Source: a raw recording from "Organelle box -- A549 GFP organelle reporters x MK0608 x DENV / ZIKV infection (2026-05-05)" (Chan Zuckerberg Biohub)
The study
Live A549 human lung adenocarcinoma cells carrying one GFP organelle marker and one mCherry virus reporter are imaged with or without dengue or Zika virus, and with the antiviral MK-0608 (an inhibitor of viral genome replication) or its solvent DMSO.

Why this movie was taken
It is one of 16 fields of the uninfected, 30 µM MK-0608 condition, a drug-only control beside uninfected DMSO and Zika-infected DMSO wells. Fields may overlap and are not independent replicates. Top left: GFP-tagged G3BP1, a stress granule marker. Top right: label-free phase, one plane. Bottom left: mCherry pAL17, a Zika translocation sensor; from general knowledge, such sensors are anchored in the endoplasmic reticulum and enter the nucleus once cut by the viral protease. Bottom right: merge, GFP green, mCherry magenta. Spinning-disk confocal, 0.353 µm per pixel; 4 frames at 0, 6, 12 and 18 h after the first frame. GFP is a maximum projection that may not span the whole cell depth. Fluorescence has fixed contrast, gamma 0.7, and may saturate; bleaching, drift and focus are uncorrected. Cells can move, divide or detach unseen between frames.

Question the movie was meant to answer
In uninfected cells given MK-0608, do the distributions of G3BP1 and of the sensor, or the cells' shape and number, change over 18 h?

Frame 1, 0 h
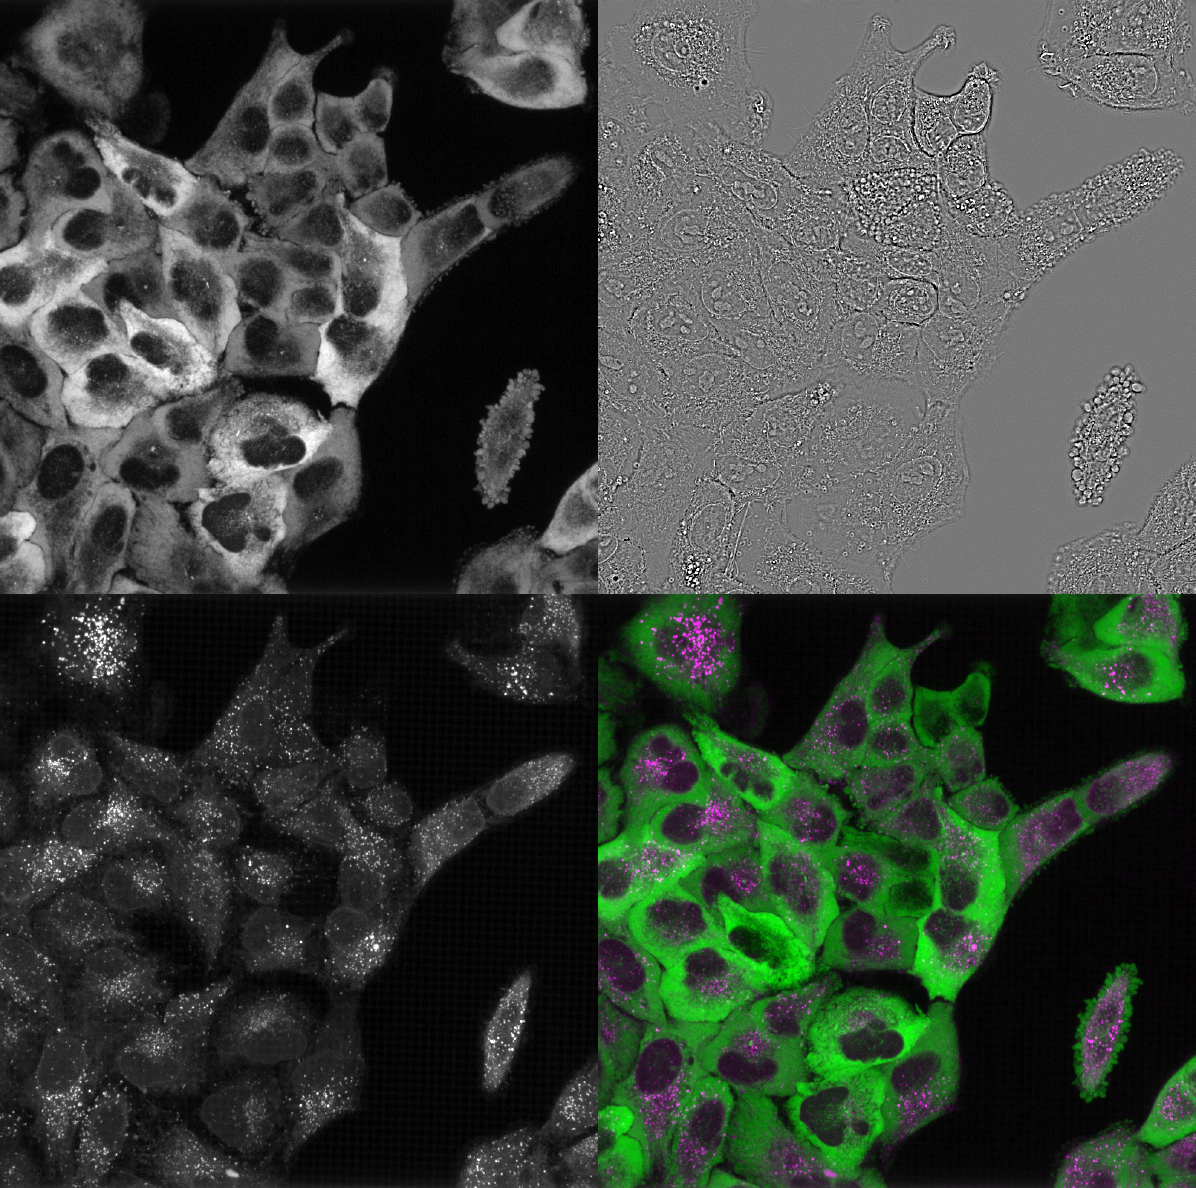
These A549 cells grow as a cohesive epithelial island with open substrate to one side, and each cell reports on two processes. G3BP1 is an RNA-binding protein that normally stays dispersed in the cytosol. When stress stalls translation, it condenses with released mRNAs into stress granules. The sensor should stay tethered to the ER unless a viral protease frees it to enter the nucleus. MK-0608, a nucleoside analogue, targets viral RNA synthesis, so with no virus present, any change would point to ordinary growth, drug side effects, culture conditions or imaging.

At this first time point, the cells look largely unstressed. G3BP1 fills the cytoplasm smoothly and is mostly excluded from nuclei, with only a few tiny puncta and no widespread large granules. Its level differs greatly between neighbours, probably reflecting uneven reporter expression. The sensor forms a dim cytoplasmic haze plus bright puncta, often clustered beside the nucleus. These are probably lysosomes or related vesicles, where mCherry stays fluorescent (PMC3931630), and are not evidence of cleavage; no cell shows strong nuclear filling.

Most cells are spread and in contact, several with lobed or multiple nuclei. One isolated cell is blebbing: G3BP1 enters its blebs while the sensor stays in the cell core, as expected if cytosol flows into blebs faster than membrane organelles. Whether that cell is dying or migrating is unclear.

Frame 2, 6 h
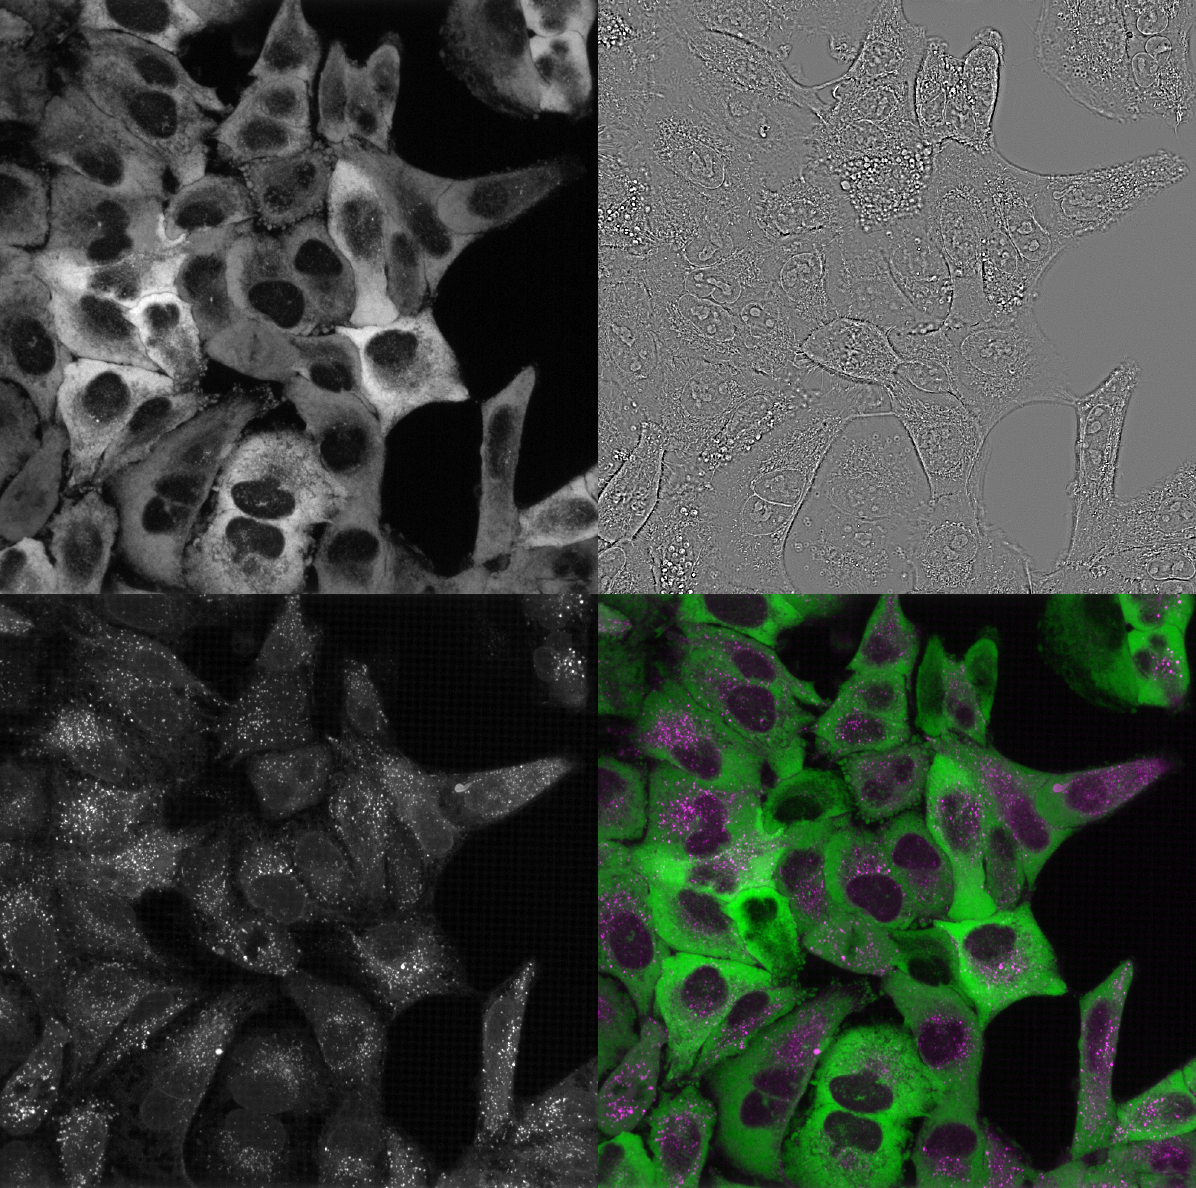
Over these six hours the epithelial sheet remodels and divides without a visible stress response. G3BP1 stays smooth in the cytoplasm with only sparse puncta, so there is no sign of widespread stress granule assembly. The sensor remains in puncta and cytoplasmic haze, with no strong nuclear filling.

Cells at the free edge now stretch between corner attachments, leaving concave margins that suggest actomyosin tension, and neighbours have rearranged. The isolated blebbing cell, if it is the same one, has lost its blebs, elongated and met its neighbours. That argues against it having been dying and fits re-spreading or migration. A blebbing, vesicle-rich cell within the sheet persists, so surface blebbing is not resolved everywhere.

Two cells have lost their nuclear shadow and are probably in mitosis. In the central one, G3BP1 surrounds a faint dark bar while the sensor is cleared from the same central zone, as expected when chromosomes line up inside a spindle that excludes ER and vesicles (in other human cells, PMC9066052). The second, farther inside the sheet, has smooth G3BP1 around an irregular dark patch, also with a gap in the sensor, so its chromosomes may not be aligned. Cells are therefore probably still entering mitosis in the drug, as they also appear to in uninfected solvent wells.

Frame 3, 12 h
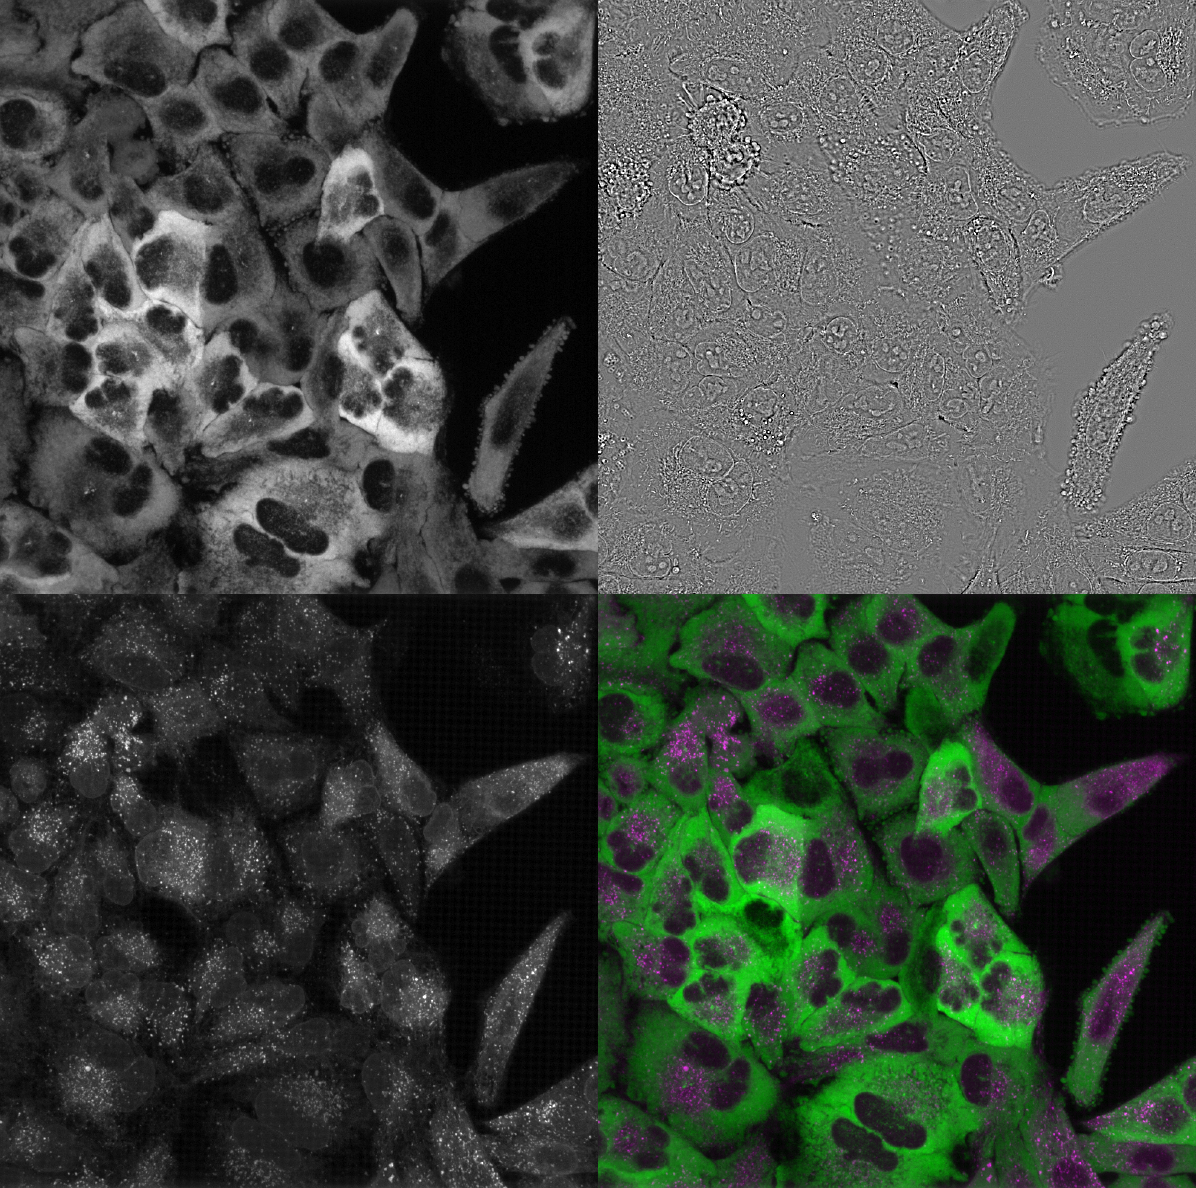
Cells complete division and the sheet becomes more crowded while G3BP1 stays dispersed, so growth proceeds without a widespread stress granule response. Where the central cell showed a metaphase-like bar six hours earlier, two nuclei now flank the former plate, each with its own cluster of sensor puncta on the side facing the other, in cytoplasm of similarly low G3BP1 level. They are most likely its daughters. At the free edge, a tight group of about three takes the place of one strongly G3BP1-positive cell, and the similar group inside the sheet has also grown. Division with inheritance of reporter level probably contributes, though cells moving in could do the same.

Many of these cells now have deeply lobed nuclei, with G3BP1-filled cytoplasm and sensor puncta in the indentations. This could reflect recent mitotic exit, crowding or faulty chromosome segregation. Uninfected cells given only solvent have similarly lobed nuclei, so the shape does not need the drug.

Neighbouring cells have spread into the gap at the free edge. The elongated cell there has detached from them and blebs along its length, suggesting weakened adhesion with cortical contraction. Two abutting, rounded, rough-surfaced cells within the sheet share a low G3BP1 level and lack clear nuclear shadows. They may be finishing division, though dying is not excluded. The sensor remains mainly punctate and cytoplasmic, with only faint nuclear signal and no clear sign of cleavage.

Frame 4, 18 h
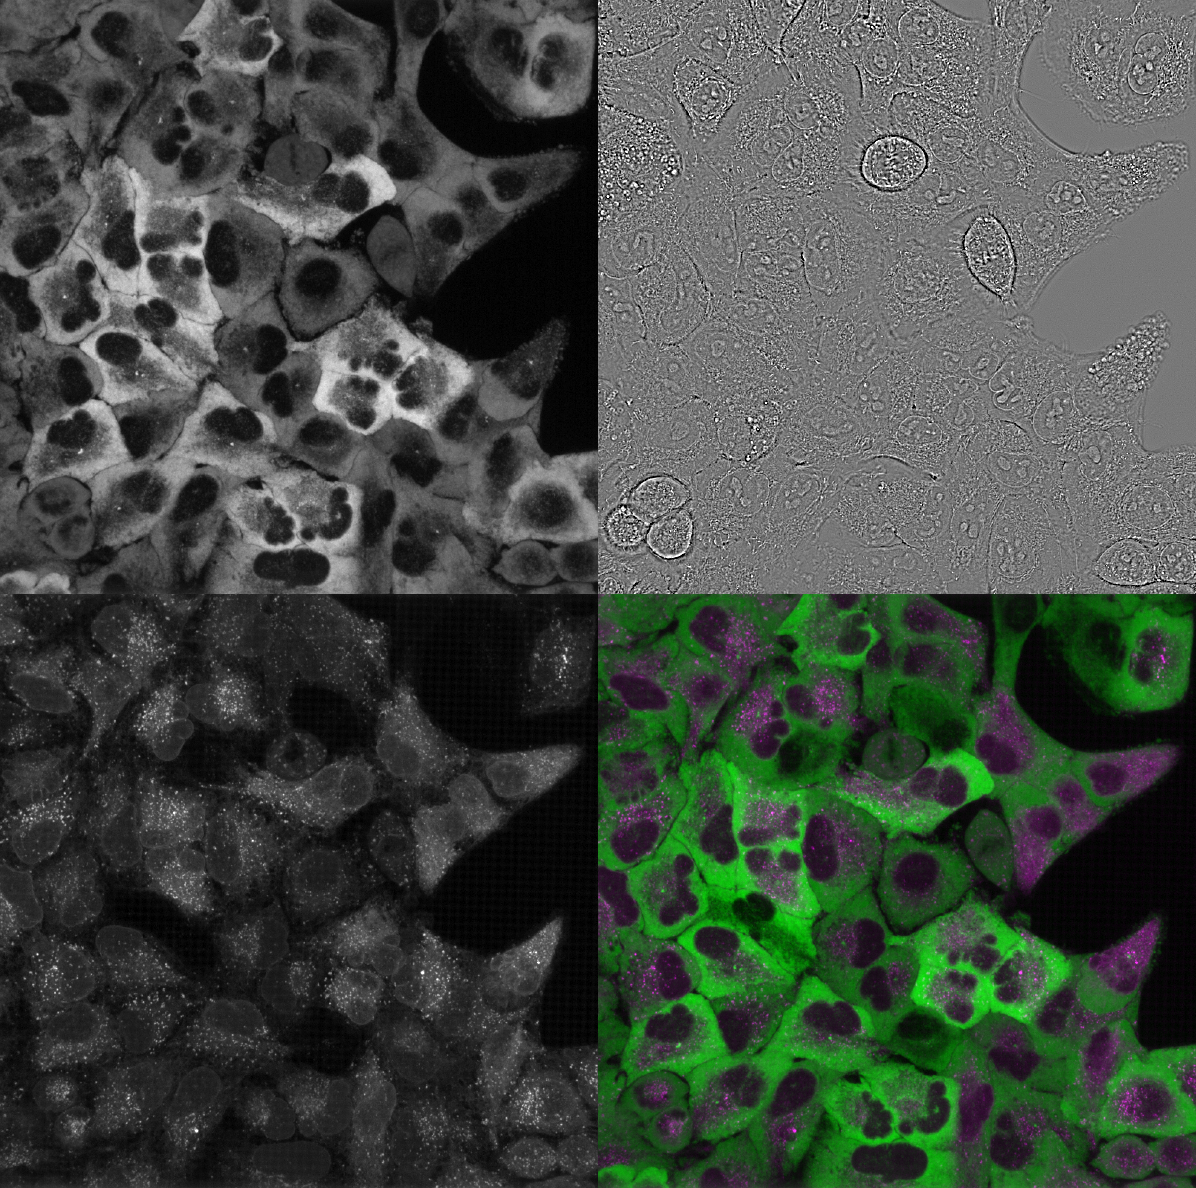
The cells are still cycling after 18 h in the drug. In one rounded cell, G3BP1 surrounds a straight dark bar and there is no nuclear shadow, as expected when chromosomes align at metaphase; the sensor is cleared from the same zone. A second rounded cell also lacks a nuclear shadow and is probably mitotic. Inside the sheet, one strongly G3BP1-positive cell has given way to two neighbours with mirrored, lobed nuclei, which strengthens division as a source of crowding. The rough rounded pair is gone without visible remains and spread cells fill its place, which favours division over death. Of two large nuclei that lay side by side, one remains, and two small cells with lobed nuclei occupy the other's place. Each nucleus had its own sensor cluster, so the simplest reading is that one of two closely apposed cells divided. Elsewhere, three rounded cells form a cluster, but only two show reformed, crescent-shaped nuclear shadows and matching sensor clusters. They are probably sisters; whether the third shares their origin is unknown.

At the free edge, the elongated cell, if it is the same one, has rejoined the advancing sheet while its free side still blebs. Its detachment was reversible, and blebbing does not require it to be isolated. G3BP1 shows only isolated puncta, and the sensor remains punctate with faint nuclear signal, so neither suggests widespread stress or cleavage. The sensor puncta have dimmed since the start, as in uninfected solvent wells, so this is not specific to the drug.

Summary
These A549 cells kept growing, moving and dividing for 18 h in MK-0608 while both reporters stayed near their resting state. G3BP1 would condense with stalled mRNAs if stress blocked translation, and the sensor should move into nuclei if a viral protease cut it. At 0 h, G3BP1 was smooth in the cytoplasm, and the sensor formed a haze and puncta, probably partly lysosomal. By 6 h, edge cells had stretched between attachments, the isolated blebbing cell had apparently re-spread, and two cells without nuclear shadows were probably mitotic. By 12 h, two nuclei flanked the former plate of the central one, a tight group of about three strongly G3BP1-positive cells occupied the place of one at the edge, many nuclei looked lobed, and the elongated cell was detached and blebbing again. At 18 h, a rounded cell with a metaphase-like bar showed that cycling continued, and one of two large apposed nuclei had given way to two small cells. Cells covered about 67% of the field at the start and 90% at the end.

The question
Largely answered for this field. G3BP1 stayed diffuse in all four frames, with isolated puncta but no widespread stress granules. Granules that formed and dissolved between frames would be missed; in an uninfected solvent field, one cell carried bright granules in a single frame only. The sensor stayed mainly punctate and cytoplasmic. Its median ratio of nuclear to surrounding signal stayed near 1 (0.9 to 1.1), whereas in a Zika-infected solvent field it rose from 1.0 to about 4 and bright G3BP1 granules appeared, so both reporters can respond. Sensor puncta dimmed over time, but similarly in uninfected solvent wells. Shape and number did change: the field grew more crowded through division and possibly movement into view, edge cells re-spread, and lobed nuclei became more conspicuous. Two uninfected solvent fields also spread (45 to 76% and 58 to 84% cover), with lobed nuclei, blebbing edge cells and mitotic-looking cells. Nothing here therefore points to the drug, although a small effect cannot be excluded from a few fields of single wells.

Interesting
First, a group of three cells appears at the edge within 6 h where one strongly G3BP1-positive cell with a single nucleus had been. Two ordinary rounds of division would be too fast. Multipolar division could explain it, as binucleated lung cells can divide into three (PMC5355243), but so could an unseen neighbour moving in. My confidence is low to moderate. The rounded trio at 18 h is weaker evidence, because only two of its cells match. Imaging every 5 minutes with DNA and centrosome markers would tell.

Second, lobed nuclei are conspicuous from 12 h, often in these crowded groups, though some exist at 0 h. Faulty segregation, mitotic exit with separate chromosome masses, or crowding could cause them. Uninfected solvent cells show them from their first frame, so they are probably a trait of this cell line or its culture. I am confident of the shapes but not the cause. Blinded scoring across all wells, with lamin and micronucleus staining, would test whether the drug changes their frequency.

Third, the edge cell blebs, spreads, blebs again and apparently rejoins the sheet while still blebbing. This suggests reversible cortical contraction rather than death, and shows that blebbing and attachment can coexist. My confidence is moderate, since its identity between frames is inferred. Fast imaging with a caspase reporter, myosin II marker and ROCK inhibitor would test it.

